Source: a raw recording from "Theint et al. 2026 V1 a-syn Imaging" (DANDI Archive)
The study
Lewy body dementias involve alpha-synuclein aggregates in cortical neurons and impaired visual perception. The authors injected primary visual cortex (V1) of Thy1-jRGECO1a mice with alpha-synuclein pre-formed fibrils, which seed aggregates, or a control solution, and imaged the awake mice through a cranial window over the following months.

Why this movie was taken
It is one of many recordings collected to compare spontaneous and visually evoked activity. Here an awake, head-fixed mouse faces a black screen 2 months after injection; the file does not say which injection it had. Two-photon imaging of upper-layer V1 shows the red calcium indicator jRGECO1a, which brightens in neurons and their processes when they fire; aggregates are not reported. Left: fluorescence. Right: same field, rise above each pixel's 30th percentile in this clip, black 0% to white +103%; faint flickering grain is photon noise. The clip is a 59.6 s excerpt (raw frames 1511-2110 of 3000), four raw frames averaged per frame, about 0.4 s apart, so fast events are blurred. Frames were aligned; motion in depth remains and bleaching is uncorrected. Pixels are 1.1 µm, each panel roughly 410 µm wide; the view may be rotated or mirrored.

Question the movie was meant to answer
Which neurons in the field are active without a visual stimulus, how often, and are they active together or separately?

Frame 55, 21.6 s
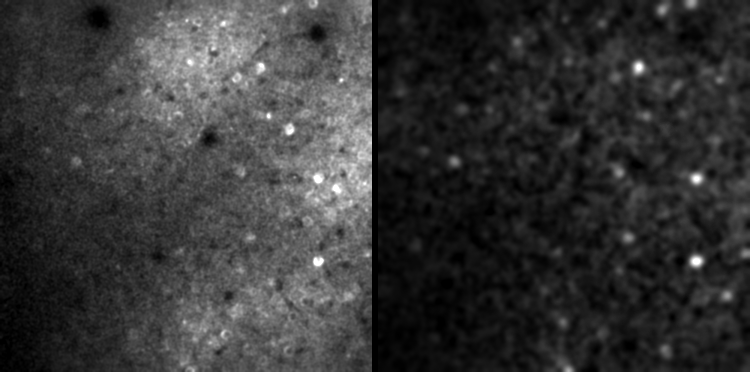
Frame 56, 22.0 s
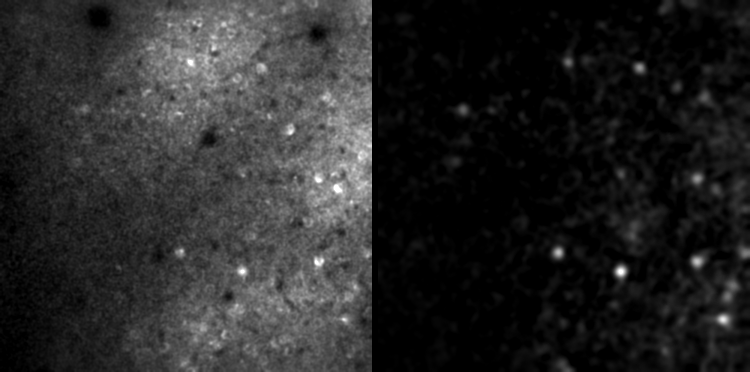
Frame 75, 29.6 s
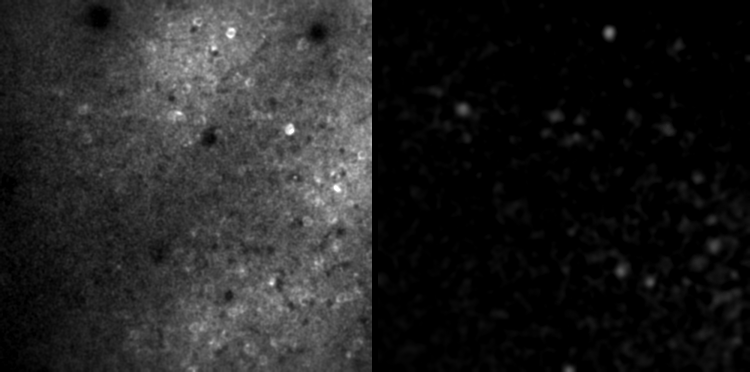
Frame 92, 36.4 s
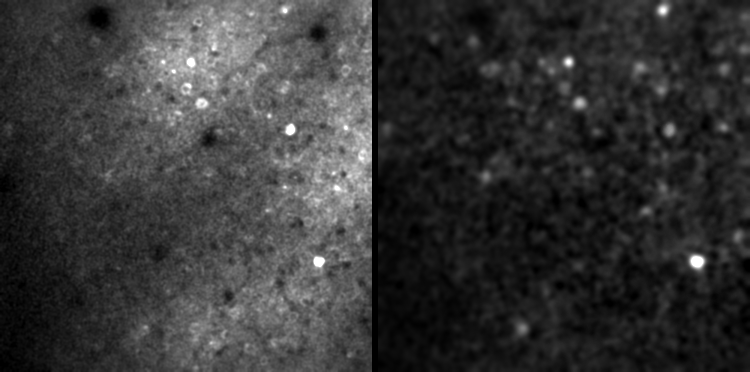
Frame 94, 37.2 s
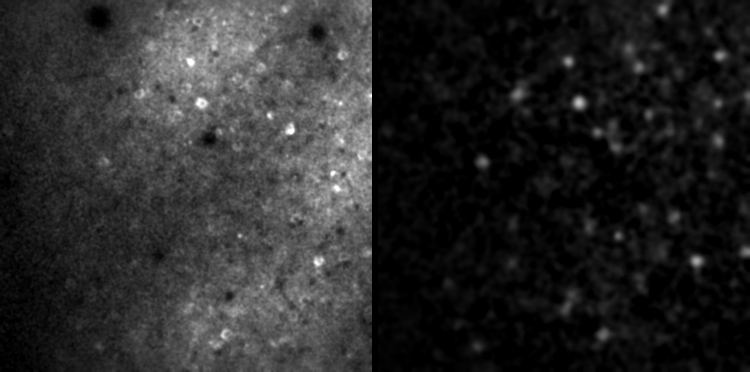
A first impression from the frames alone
Three broad rises appear to bring up the same small constellation of cells. Seen: at 21.6-22.0, 36.4-37.2 and 46.4-46.8 s the upper-edge cell, the compact upper-field cell and the lower-right neuron brighten at matching positions in all three episodes; the compact cell appears by 22.0 s in the first. The notes stressed changing leaders and did not make this comparison. The upper-edge cell is also up in other rises (50.0, 54.4-54.8 s). Inference: this could be a repeating ensemble recruited by a shared input. It could equally be one repeated displacement in depth that brings the same cells into the plane, since these are the rises where rings and gaps changed. Either answer matters: the first contradicts purely changing membership, and the second gives a fingerprint for finding motion frames.

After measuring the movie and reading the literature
Two activity surges share neurons; three-surge pattern fails
In a mouse facing a black screen, two bursts of visual-cortex activity ten seconds apart lit up 22 of the same 316 spots when about 6 were expected, but the proposed pattern repeating in three bursts rests on three hand-picked cells and is not clearly beyond chance.

The question was whether three spontaneous surges in visual cortex, at 21.6, 36.4 and 46.4 s, recruit the same few neurons, or whether the tissue moved in depth and brought the same cells into view.

The tests that went against the idea come first. Counting cells active in all three surges, against shuffles that keep each cell's activity rate and each moment's active count, gives 2 of 316 where 0.9 is expected (p 0.23). Looser and stricter thresholds reach significance, so this is not a clean negative. The first surge shares no more with the other two than chance: 6 against 4.5, and 4 against 5.2. The overlap test was also negative in 0 of 2 other movies. No z-stack, behaviour trace or full recording was available.

What is seen: the 3 named cells do brighten in all 3 surges. They are not one unit. In the first surge the upper-edge cell had been bright for over two seconds and faded before the compact cell peaked; each has events alone; and the compact cell is silent in the next large surge.

The part that survives is narrower: the second and third surges share 22 of 316 spots where 6.1 are expected, and no shuffle produced any pair as extreme among 1,685 distant window pairs. Merging close spots, or using only the bright part of the field, keeps the result.

Depth motion is the main threat. Frames in the surges match the average anatomy slightly less well, the two surges resemble each other in dark-spot structure, and such resemblance weakly predicts overlap across the clip (r 0.12). Shared dimming is also raised. But removing 20 components of dark-spot structure from every trace leaves 11 shared spots against 2.4, and dark spots show no loss of contrast where simulated shifts or blur do. I put depth as main cause at about 15%. The same regression abolishes the excess overlap with the surge at 49 s, so that is not claimed.

Processing: the shared contrast setting cannot create the overlap, and I used the fluorescence panel, not the percentile-based right panel. Averaging four raw frames merges events within 0.4 s, so 'together' means only that. Rigid alignment leaves depth motion. The clip is 600 of 3,000 raw frames chosen before I saw it, so how often surges repeat is unknown.

Why the two surges match (shared input, wiring or movement) is untested. Recurring spontaneous ensembles with core neurons are established in awake mouse visual cortex (PMC8376248); one more pair adds little. The source paper could not be opened, and nothing here bears on synuclein.

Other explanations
1) Chance plus active cells explains the trio in all three rises. For: p 0.23 and 0.33; both pair links to rise 55 at chance; two of the cells are active in 11-13% of frames. Against: p 0.0005 at z>2.5 and 0.03 at z>4. About 60%.
2) One repeated displacement in depth causes the 92/117 overlap. For: in the rises frames match the median anatomy less well (0.792-0.812 vs median 0.831); 92 and 117 windows resemble each other in dark-spot structure (0.27, 98.6th percentile) and such resemblance weakly predicts overlap across all pairs (r 0.12, p<0.002); dark spots predict the upper-edge cell (r 0.28, p 0.016); shared dimming is also raised (169 px vs 40 in random pairs). Against: overlap survives regression; mean dark-spot contrast at 92 is -0.09 where a simulated 2-px sideways shift gives 0.80 and a 20% blur mix about 0.4-0.5; the three cells start and stop separately. These simulations are not true z-shifts, and the best anatomy-matched windows matched too weakly (0.13 at most) for their low recruitment to count. About 15% as main cause; 30% as contributor, mostly to the upper-edge cell.
3) Global brightening lifts every spot. Against: local neuropil is subtracted and rise 55, as bright overall as 92, does not share the set. About 8%.
4) Running, whisking or arousal recruits movement-responsive cells: compatible with the best reading, untestable here.
The excess of rise 124 with 92 and 117 disappears after dark-spot regression (4 vs 3.8, 3 vs 4.0), so I do not claim it.

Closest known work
Nearest: PMC8376248 (opened, passages), Long-term stability of cortical ensembles. Same: awake mouse visual cortex layer 2/3, two-photon, spontaneous activity, ensembles recurring above shuffled data with core neurons and rotating members. Differs: GCaMP6, blue screen, tracking over days to weeks, formal ensemble detection. Left as new here: only one example in one jRGECO1a mouse at a seconds scale, which adds nothing in principle.
PMC8643497 (opened, passages): fibril-seeded mice, somatosensory cortex; higher pairwise correlation during whisking, not when stationary. Differs in region, indicator and question; this mouse's injection is unknown.
PMC7318612 (opened, passages): axial shifts of several microns in awake V1 alter intensity, mainly of boutons; supports taking the depth rival seriously.
Others in checks were seen only as search openings.

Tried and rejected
- Circular-shift shuffles gave p near 0 to 0.05 but destroy the surges, so crowded frames always look alike; replaced by rate- and count-keeping shuffles.
- A first anatomy model predicted the upper-edge cell (CV R2 0.54) and lower-right cell (0.37), not the compact cell (-0.01). Its pixels include neuropil. With dark holes away from the trio and slow trends removed, r fell to 0.28, 0.04 and 0.10 (edge, lower-right, compact). A less strict hole set gave 0.41, 0.48 and 0.14.
- Vessel shadows changed inconsistently; the corner vessel deepened relative to its surround with global brightness (r -0.74).
- Windows 49 and 92, and 49 and 119, also resembled each other (13 and 10 shared); the set is partly active at 49 (9 of 22) and 124 (10 of 22), so it is not exclusive to the two peaks.
- Frames 94 and 119 share 1 of 18 and 17: the overlap is at the peaks.
- Residual sideways shift is within about 0.4 px.

